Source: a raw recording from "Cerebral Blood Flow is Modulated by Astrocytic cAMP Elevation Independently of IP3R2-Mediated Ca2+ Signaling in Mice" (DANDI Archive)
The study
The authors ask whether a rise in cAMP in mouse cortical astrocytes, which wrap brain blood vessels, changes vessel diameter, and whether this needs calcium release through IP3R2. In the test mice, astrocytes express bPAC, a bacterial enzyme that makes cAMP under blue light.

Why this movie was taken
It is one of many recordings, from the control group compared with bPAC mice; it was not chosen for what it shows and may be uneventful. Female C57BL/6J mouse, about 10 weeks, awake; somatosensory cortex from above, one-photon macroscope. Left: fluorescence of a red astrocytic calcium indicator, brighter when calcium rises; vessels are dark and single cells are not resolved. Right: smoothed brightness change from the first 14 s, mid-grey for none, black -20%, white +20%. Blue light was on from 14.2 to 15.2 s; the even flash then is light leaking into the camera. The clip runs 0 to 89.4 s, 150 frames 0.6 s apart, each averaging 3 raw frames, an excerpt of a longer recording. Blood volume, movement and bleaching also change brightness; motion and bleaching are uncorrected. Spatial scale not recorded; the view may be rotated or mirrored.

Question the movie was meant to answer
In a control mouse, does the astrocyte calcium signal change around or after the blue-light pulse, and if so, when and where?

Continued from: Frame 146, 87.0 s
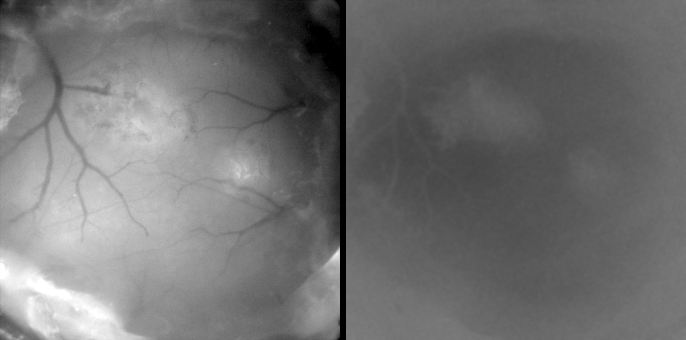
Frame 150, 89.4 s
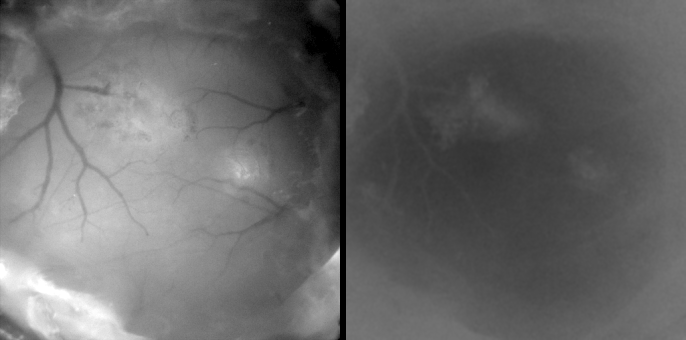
The astrocyte network sinks back to a low state almost as deep as that at 66 s as the clip ends, about 73 to 74 s after the pulse. Exposed cortex slides from roughly 6 to 7% below the baseline average to about 9% below, and about 11% below between the large vessel tree and the mottled patches. Most of this loss comes by 88.2 s. The patches shrink to sharply outlined cores as bordering tissue finishes its late fall. Bone and rim lose little, so calcium recovery and absorbing blood probably outweigh bleaching here.

The tree stays relatively bright, with its long daughter branch clearest at 88.8 to 89.4 s. Its trunk is wider than usual until 88.8 s and at its usual width at 89.4 s, consistent with falling blood content after the episode, or a slight focus shift.

Across the clip, broad rises recur irregularly, one before the light and others long after. The rise just after the pulse was smaller than the one before it, so this trial shows no distinct light response, although a startle contribution cannot be excluded.

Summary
Astrocytes form a continuous network through the cortex and wrap its vessels. From other work, arousal or movement raises their calcium together across wide areas (PMC10089924), through noradrenaline acting on α1-adrenergic receptors (PMC7710743) and largely IP3R2 release (PMC12293227). Here the cortical signal cycled irregularly between low states and broad rises. It was low at 0 to 5 s, rose abruptly by 6.6 s, peaked 10 to 15% above the baseline average at 9.0 to 9.6 s, and was falling before the blue light. The leak hid tissue signals at 14.4 s. A smaller rise of 6 to 8% peaked at 19.2 s, and a weak one crested near 33 s, still below average. Stronger rises crested at 54 to 55 s and 81 to 83 s, and a short one at 76.2 s, which gained about 7% from its trough without reaching average. The long trough at 60 to 73 s and the final one reached about 9 to 10% below average, partly through bleaching. Calcium probably contributes to these cycles, but absorbing blood and movement probably shape them too. The trunk of the large vessel tree changed width slightly but repeatedly: about 4 to 6% narrower at onsets, and 3 to 5% wider after the largest crests.

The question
This movie answers partly. During the pulse, leaked light hides any astrocyte calcium change (14.4 s). Afterwards the signal does change: the falling cortex is 1 to 2% above average at 15.6 s, peaks at 19.2 s, and drops below average by 21.6 to 23.4 s. That rise covers most of the exposed cortex, but its peak is about half that of the rise before the light, and similar rises come roughly 37 and 64 s after the pulse (52.2 and 78.6 to 82.8 s). I therefore see no distinct light response. Other control recordings are mixed: two, one from this mouse, show no rise in the first 5 s, while one shows a large rise starting at the pulse. Startle in some trials thus remains possible, and uncorrected movement and blood volume prevent a clean calcium reading.

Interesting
First, the large vessel tree often brightens and its trunk narrows at the onset of a rise (6.6, 52.2, 73.8 to 75.6 s); it darkens, sometimes widening, near or after the crest (10.2, 84.0 s), while the opposite vessels barely change. The tree may briefly lose and then gain blood. Large draining veins lose haemoglobin early at the onset of running, before arteries gain it (PMC11931294), so this could be a vein compressed or constricted; whether it is artery or vein is not shown. The same trunk also narrowed during rises in another awake recording, but not under anaesthesia, where no rises occurred. Confidence is moderate, because the change is under half a pixel and movement could contribute. Motion correction, haemoglobin reflectance imaging and pupil or locomotion tracking would test it.

Second, the rim and upper margin usually change first, about 0.3 to 0.8 s before most of the cortex, which points to a meningeal blood or movement component. Within the cortex, the tree's territory swings most and leads by only 0.1 to 0.2 s on the rise and 0.2 to 0.4 s on the fall, while tissue bordering the mottled patches swings nearly as much but later. Noradrenaline input, astrocyte responsiveness or blood supply may differ regionally. I am fairly sure of the order, but not of its cause. Repeated trials with a calcium-insensitive red reporter, then noradrenergic blockade, would separate these.

Third, the mottled and small patches swing less than the tissue around them, but about as much as cortex farther away, and they gain the most leaked light. They may be scar, thickened meninges or regrowing bone that adds calcium-independent fluorescence or scatters light. Confidence is moderate; spectral or two-photon imaging and histology would tell.

